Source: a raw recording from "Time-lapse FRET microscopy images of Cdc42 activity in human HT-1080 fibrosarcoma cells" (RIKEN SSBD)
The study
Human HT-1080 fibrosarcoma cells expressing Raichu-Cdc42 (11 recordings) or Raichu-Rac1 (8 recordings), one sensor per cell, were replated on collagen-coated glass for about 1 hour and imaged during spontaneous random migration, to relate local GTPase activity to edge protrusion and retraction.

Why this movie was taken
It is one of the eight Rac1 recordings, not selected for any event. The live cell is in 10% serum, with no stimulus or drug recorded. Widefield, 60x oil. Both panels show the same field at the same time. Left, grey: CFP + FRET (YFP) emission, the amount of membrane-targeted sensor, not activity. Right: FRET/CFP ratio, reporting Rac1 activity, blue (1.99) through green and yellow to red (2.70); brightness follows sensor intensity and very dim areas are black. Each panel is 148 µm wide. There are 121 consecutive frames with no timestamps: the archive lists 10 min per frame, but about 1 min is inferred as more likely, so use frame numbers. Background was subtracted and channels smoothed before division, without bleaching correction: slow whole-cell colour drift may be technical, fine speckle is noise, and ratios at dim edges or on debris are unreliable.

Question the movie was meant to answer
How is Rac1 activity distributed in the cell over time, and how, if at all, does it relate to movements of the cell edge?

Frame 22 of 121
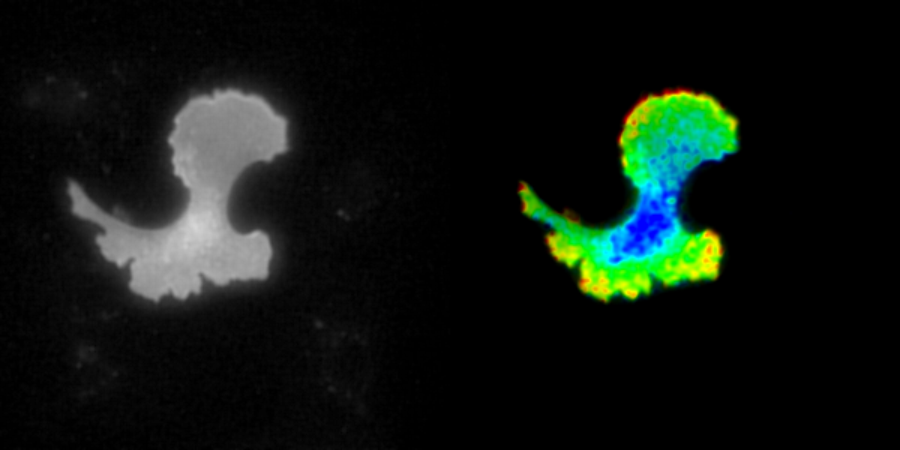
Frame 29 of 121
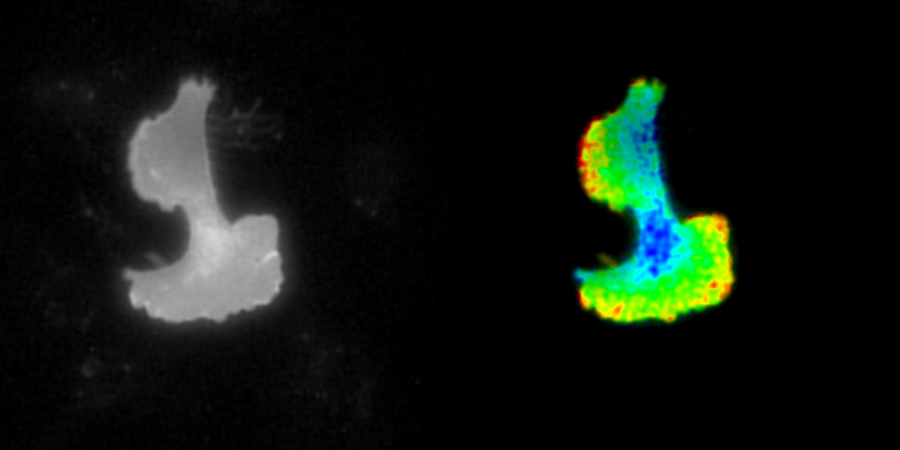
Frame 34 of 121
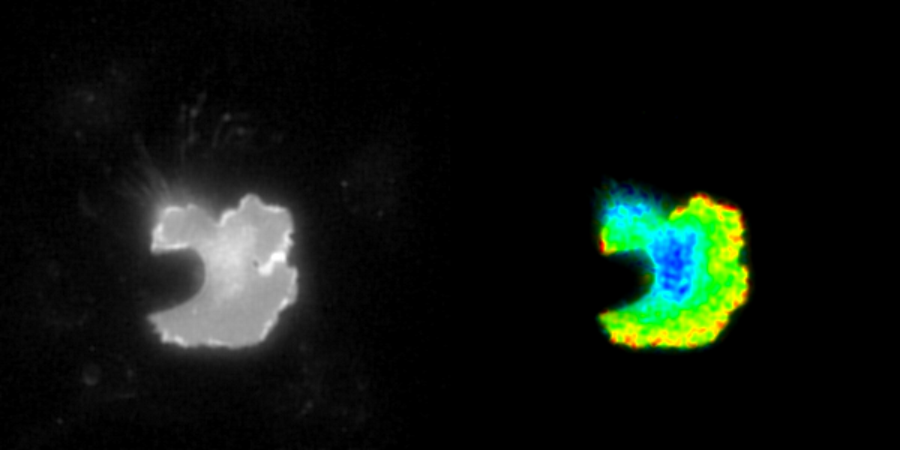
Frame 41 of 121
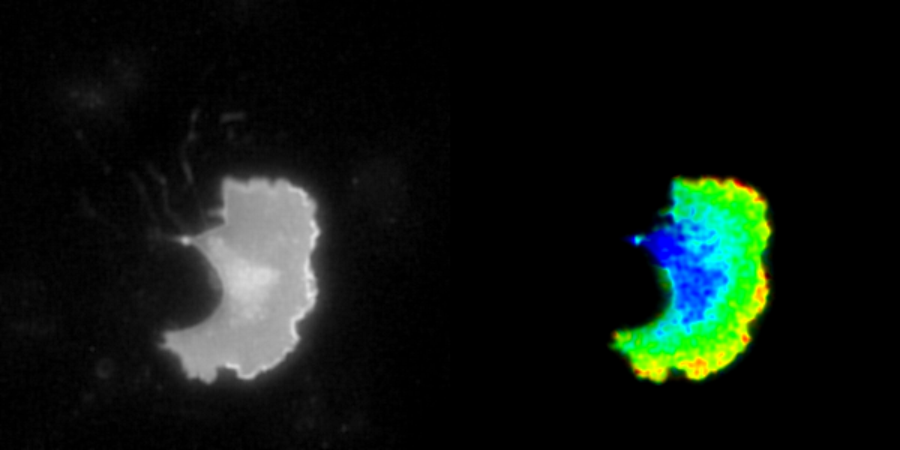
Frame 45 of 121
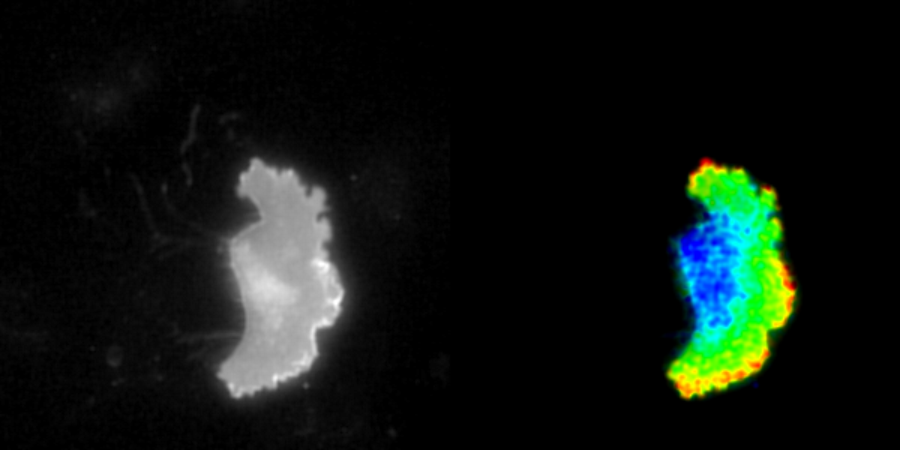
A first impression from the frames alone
Rac1 activity drains from whole still-spread lobes several frames before abrupt collapse. Frames: at 25 half of the upper fan is low-ratio yet still fully spread, and by 28 that half has gone, leaving fibres. Notes record the same order in three later collapses while the surviving rim keeps its ratio. Inference: a lobe may be switched off in advance by local GAP action or loss of exchange factor, with adhesions holding the inactive lamella until myosin tension breaks them. This would make local inactivation an early warning of retraction. Early tension or thickening could also lower the ratio first, and the correlation cannot separate these.

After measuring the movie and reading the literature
Rac1 fades as a cell lobe stalls
In crawling cancer cells the Rac1 sensor signal fades in parts of the cell that are about to snap back, but it fades as or after the edge stops advancing, so it is a warning of collapse in three of four cells rather than a proven cause, and the order was already noted in the same kind of cell in 2008.

Not tested here: whether Rac1 loss causes collapse. That needs Rac1 perturbation with myosin, RhoA or adhesion imaging and faster frames, none of which exist in this dataset. Testable against the finding: whether the fall leads edge slowing. It does not (ratio first in 1 of 34 losses).

This fibrosarcoma cell crawls by throwing out broad lobes, some of which detach and leave retraction fibres. The reader saw Rac1 ratio drain from such lobes. The fall is real: in the half-fan lost between frames 25 and 26 it goes from 2.37 to 2.14 in five frames while surviving rim rises slightly, and 35 of 43 large losses in four movies show a fall.

The described lead is overstated. The bay beside the fan starts cutting in at frame 21, when the ratio starts down. At 33->34 edge and ratio fall together; at 47->48 the ratio leads. Half of the fall comes before, with and after net withdrawal in 11 events each of 33; its first quarter leads in 25 of 33, by about one frame. Protrusion, however, has slowed first in 26 of 34 losses, and in all four cells ratio correlates better with past than with coming displacement. The simple account is that Rac1 follows edge motion.

Evidence on the other side matters. At edges still quiet, drained patches are lost within six frames more often than undrained ones in three of four cells (0.67 v 0.38, 0.44 v 0.13, 0.61 v 0.16); cell08 is inconclusive. So the fall is a useful warning of withdrawal in those cells, though many drained patches survive, and in the main movie prediction beyond three frames is near chance.

Could processing have made it? Whole-cell ratio is steady, no frames repeat, depth is held. Dimming is the serious concern: ratio and intensity changes correlate 0.71 in the main movie. The excess loss persists at flat intensity, but on only 16 drained patches there. Colour decoding and smoothing limit amplitude, and movie frames limit order to about one frame. Losses were selected by size and patches overlap.

The nearest paper opened, PMC2573959, used the same cell line and sensor: a large retraction preceded by local Rac1 decrease, similar in other cells, with the same hypothesis. The probable source reports the average order and activity-based prediction. Light-driven Rac1 inhibition enhances retraction in HT1080, which keeps a causal role possible. What is left as new is only the counting over abrupt losses. GAP action, exchange-factor loss and adhesion hold remain inference.

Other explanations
1. Inactivation comes first and triggers collapse (reader's reading). For: of patches whose edge lost under 8 um2 in the last 3 frames, drained versus undrained patches are more than half lost within 6 frames in 0.67 v 0.38 (main, 116 drained), 0.44 v 0.13 (cell02, 167), 0.61 v 0.16 (cell07, 99); intervals of the difference exclude zero. Cell08: 0.31 v 0.09, 13 drained, interval includes zero. Low ratio at non-approaching edges predicts loss within 3 frames: AUC 0.68, 0.66, 0.61, 0.55 (last includes 0.5); drain 0.73, 0.65, 0.47, 0.68 (main, cell02, cell08, cell07). Against: protrusion slows first in 26/34; about one third to two thirds of drained quiet patches survive 6 frames; only 47-56% of collapsing quiet patches had drained in the three cells; main-movie prediction at 3-6 frames is AUC 0.59 (0.49-0.67). Likelihood about 20%.

2. Thickening. Sensor intensity falls in main (0.54->0.43) and is flat in cell02, so thickening is not supported. Tension untested.

3. Dimming or background subtraction. Ratio and intensity changes correlate 0.71 (main), 0.24, 0.49, 0.67, so dimming may inflate the fall. At flat intensity the excess loss remains: 0.69 v 0.39 (only 16 drained), 0.45 v 0.11 (65), 0.50 v 0.11 (24) in main, cell02, cell07. Likelihood about 9% as the main cause.

4. Depth, bleaching, repeated frames. Depth band fixed, whole-cell ratio 2.26-2.34, no repeats. Likelihood about 3%. Focus was not measured separately.

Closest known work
Nearest: PMC2573959 (opened). HT1080, Raichu-Rac1, 1-min frames; a large retraction 'was preceded by a local decrease in Rac1 activity', similar patterns in other cells (data not shown), and the decline 'may contribute to the subsequent cell-edge retraction'; on average morphology precedes activity by 6-8 min. Same: cell line, sensor, observation and hypothesis. Left as new here: counts over abrupt losses, surviving-patch comparison, and order against slowing.

PMC4669460 (opened): probable source; same average order; activity history predicts displacement. Not aligned on collapse.

PMC8942371 (opened by passages): HT1080, Rac1-2G; Rac1-GTP low at maximal protrusion velocity, before slowing; light-driven Rac1 inhibition restricts protrusion and enhances retraction. Differs: seconds scale, 1-2 um rim, soft gel; its order (Rac1 low before slowing) is not the order measured here.

PMC4766498 (opened by passages): REF52; edge Rac1 stays on in stalling, off at retraction. Differs: drug-induced.

PMC10724141 (not opened, abstract): Rac tightly coupled to protrusion.

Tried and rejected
Delta against depth-matched surviving rim was negative in 35/35 kept events, but the reference was chosen for survival, so this is partly circular and not used as proof. The first onset lag (half-fall at or before last near-peak area in 19/35, after it in 16/35) was replaced by separate gain and loss. The unsmoothed slowing test gave slowing first 25/33, same 8/33, ratio first 0/33 at half, but 10/14/9 (ratio first/same/later) at quarter-fall against half-maximum growth; the matched, smoothed test replaced it, and 1/34 (half) and 3/34 (quarter) are ratio-first, so 'never' is withdrawn. Pixel drains at stable depth (main 0.70 v base 0.55, cell02 0.47 v 0.28, cell08 0.15 v 0.18, cell07 0.53 v 0.23 lost within 6 frames) gave a weaker contrast than the patch test and the opposite sign in cell08; a check is the lobe-scale test. The low-20% figure (0.89 in main) mixes in already low interior pixels and is not used. Event 51->52 had no fall; frame 51 shows a red/green rim on a fast tail, likely channel misregistration. Border events excluded. One search returned nothing relevant.

